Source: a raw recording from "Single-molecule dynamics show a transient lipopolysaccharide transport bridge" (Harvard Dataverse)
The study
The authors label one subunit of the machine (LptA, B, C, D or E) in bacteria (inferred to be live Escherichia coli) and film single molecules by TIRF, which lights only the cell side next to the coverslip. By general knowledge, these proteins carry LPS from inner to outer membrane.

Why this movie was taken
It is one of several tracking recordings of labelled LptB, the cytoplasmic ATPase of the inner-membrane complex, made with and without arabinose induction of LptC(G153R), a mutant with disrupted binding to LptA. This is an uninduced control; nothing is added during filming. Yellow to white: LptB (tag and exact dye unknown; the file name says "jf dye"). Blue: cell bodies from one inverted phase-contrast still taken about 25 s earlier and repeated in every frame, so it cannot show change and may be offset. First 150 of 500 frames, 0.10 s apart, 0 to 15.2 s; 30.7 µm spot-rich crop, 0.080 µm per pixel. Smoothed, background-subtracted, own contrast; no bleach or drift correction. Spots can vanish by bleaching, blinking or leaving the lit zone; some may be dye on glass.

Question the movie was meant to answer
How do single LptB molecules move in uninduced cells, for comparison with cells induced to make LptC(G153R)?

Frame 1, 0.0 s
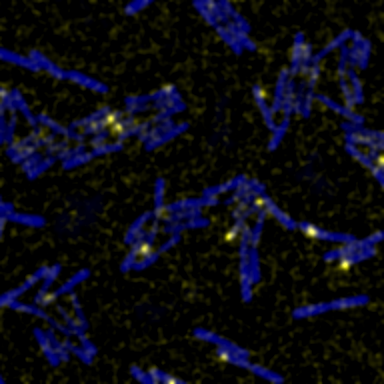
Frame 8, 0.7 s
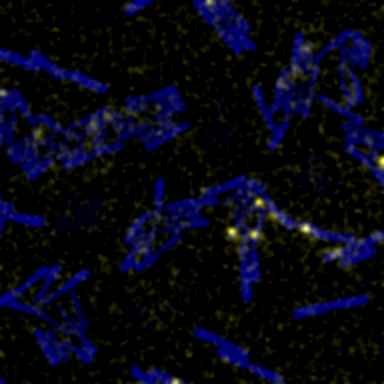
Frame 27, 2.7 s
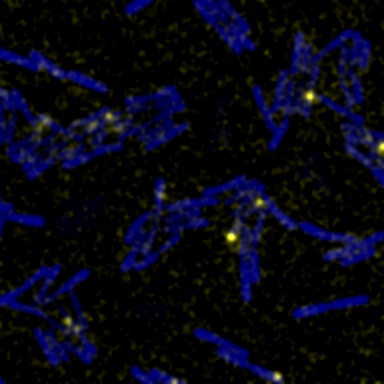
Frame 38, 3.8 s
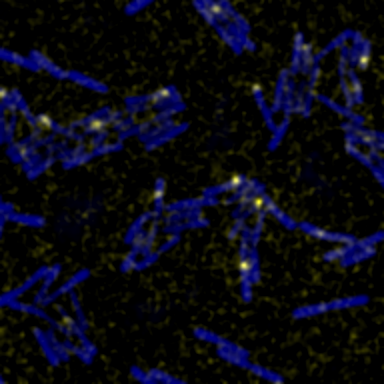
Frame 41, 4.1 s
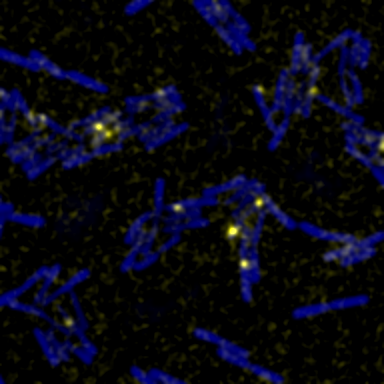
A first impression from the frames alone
LptB keeps returning to one pole while the rest of that cell stays nearly empty. Seen: signal is present at 0.0, 2.1, 3.8 to 4.3, 6.9, 7.8 to 9.1, 9.9, 12.1 and 13.4 to 14.3 s, with dark gaps, while the shaft of the same arm shows almost no bright spots in the sheets. The signal is often broad and whitish, and the notes record shifts of up to about 0.5 µm, unlike stuck dye. Inference: blinking LptB may be caged in the polar cap, or fresh LptB may repeatedly arrive at a polar Lpt site. Known: old-pole envelope exchanges little material and outer-membrane proteins there are poorly mobile, so a long-lived bridge partner at a pole is plausible. A pole tilted toward the glass, or an aggregate, could also explain it.

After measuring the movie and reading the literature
One LptB spot flickers at one cell tip
In one bacterium a moving, flickering LptB spot was seen only within about a micrometre of one cell tip for 14 seconds, but across 102 tips in six movies LptB was not seen more often at tips than along the cell, and ordinary diffusion could produce this one case.

Not testable with these data: pole age, dye blinking in fixed cells, an unrelated tagged protein, and the remaining 350 frames. The cause of the pattern is therefore inferred, from one cell.

LptB is the ATPase that powers lipopolysaccharide export, attached to the inside of the inner membrane. The reader saw it return to one cell tip above an empty shaft. The pixels confirm this for 1 cell: a spot in the tip in 49 of 150 frames, in 15 short bouts, and in 0 of 150 frames in the shaft. The spot is of ordinary width, and it moves: its mean squared displacement is 0.037 µm² per 0.1 s and levels at 0.06-0.09, against 0.005-0.007 for an immobile spot.

In the dark gaps the shaft does not brighten (-220 ± 201 units); an injected blurred molecule would add 7,767, and a tenth of one 490. Diffuse light is equal at pole and arm, which weakens tilt as a cause, though neighbour scatter remains possible. The molecule may circle to the unlit side of the cap or blink; which one is untested.

Is the pole special? Three polar tracks step like the movie's 87 measured tracks, which argues against capture by a long-lived bridge. With this tip included, 102 tips in six movies average 7.2 occupied frames at the pole, 9.6 at 15 px and 7.5 at 24 px; busy-pole and busy-shaft tips are equally common, 7 of 101 each.

Against this ordinary reading: the strict pattern is rare (2 of 101 other tips), the displacement curve levels off, and free diffusion reproduces the case in only 4-13% of runs at the best diffusion coefficient, or 8-39% at lower ones. For one pre-chosen cell that hints at caging; for a cell picked from many it does not require it.

Projection and excerpting matter. TIRF projects a curved cap into a small patch and hides its far side, so gaps and apparent confinement can come from geometry alone, as the capsule simulation shows. The crop was chosen for being rich in spots, and it covers 15 of 51 s.

Nearest opened paper: TonB in the E. coli inner membrane moves within regions of about 0.27 µm radius (PMC5147803). New LPS does not enter old E. coli poles although LptD is there (PMC11898776). What remains new is one LptB example. The source paper could not be opened.

Conclusion: one mobile, flickering LptB spot was seen only in one cap for about 14 s. A polar Lpt site, recruitment or enrichment is not supported.

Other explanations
1. Non-specific caging of mobile LptB in the cap (crowding or a membrane compartment), about 0.2. For: MSD plateau, no shaft light, 4-13% chance under free diffusion at the best D. Against: picked from many cells; no population excess; MSD also bends over at some non-polar sites.

2. A polar Lpt site or long-lived bridge that holds or recruits LptB, about 0.05. For: recurrence. Against: rms step 0.19 µm vs 0.086 for the immobile spot, and typical of other LptB tracks; no enrichment in 102 tips; old E. coli poles receive no new LPS (PMC11898776). A short or mobile association is untested.

3. Repeated arrival of fresh molecules along the shaft. Low: 0 of 150 frames show one in the shaft, though the unlit side could hide it.

4. Tilt, so that only the pole is lit, about 0.05. Diffuse signal in dark frames is equal at pole and arm (about 10-12 out to 45 px) and falls to about 5 in the lower cell. This weakens tilt but does not remove it: no single spot ever proves that this shaft is lit, and scatter from neighbours is possible.

5. Dye on glass or fixed aggregate, below 0.05: the spot moves well beyond localisation error. A small mobile aggregate or dimer is not excluded (amplitudes reach 276).

6. A blurred fast molecule in the shaft during gaps: excluded down to about 10% of its light, if the shaft underside is lit.

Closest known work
Nearest opened paper: PMC5147803. Inner-membrane TonB in E. coli moves within regions of about 0.27 µm radius and shows apparent clustering. Same: confined inner-membrane motion of similar size. Differs: another protein, no polar focus, much higher fitted D. What is left as new here: one LptB example at one tip, nothing general.

- PMC11898776 (opened): in E. coli new LPS enters the cylinder and septum, not old poles, yet LptD-Halo is present there. Differs: LptD, no single-molecule motion.
- PMC9374337 (opened): cytoplasmic proteins diffuse 30-40% slower at E. coli poles. Differs: cytoplasmic; the three polar LptB tracks here are not slower.
- PMC12977461 (opened): YhdP, TamB and YdbH enriched at E. coli poles. Differs: other proteins, true population enrichment.
- PMC11912417 (opened): LptD clusters spread over the outer membrane; old LPS accumulates mildly at poles. Differs: outer membrane.
- PMC9938171 (opened): Brucella LptC and LptF at the growing pole and midcell. Differs: a polar-growing species.
- PMC10842706 (source): not accessible.

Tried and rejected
- Stuck dye: rejected by MSD against an immobile spot.
- Broad spot: rejected by fitted widths.
- Focus or illumination flicker: no correlation with whole-image mean (r=0.02) or neighbouring cluster (r=-0.05).
- Hidden blurred travel along the shaft: not seen; injected controls show the test works.
- Polar enrichment: not found in 102 tips. Uninduced alone (66 tips): 5.2 / 5.5 / 4.6 frames; induced (35): 9.9 / 17.6 / 13.2. Contrast differs between movies, so these are compared only within a movie.
- Other tips as replicates: not accepted; at least one, (241,338) in the third movie, lies in a crowded cluster where neighbours contribute. The automatic tip finder also missed the V tip, which was added by hand.
- Not available: frames 151-500, pole age, fixed, unlabelled or unrelated-protein controls.

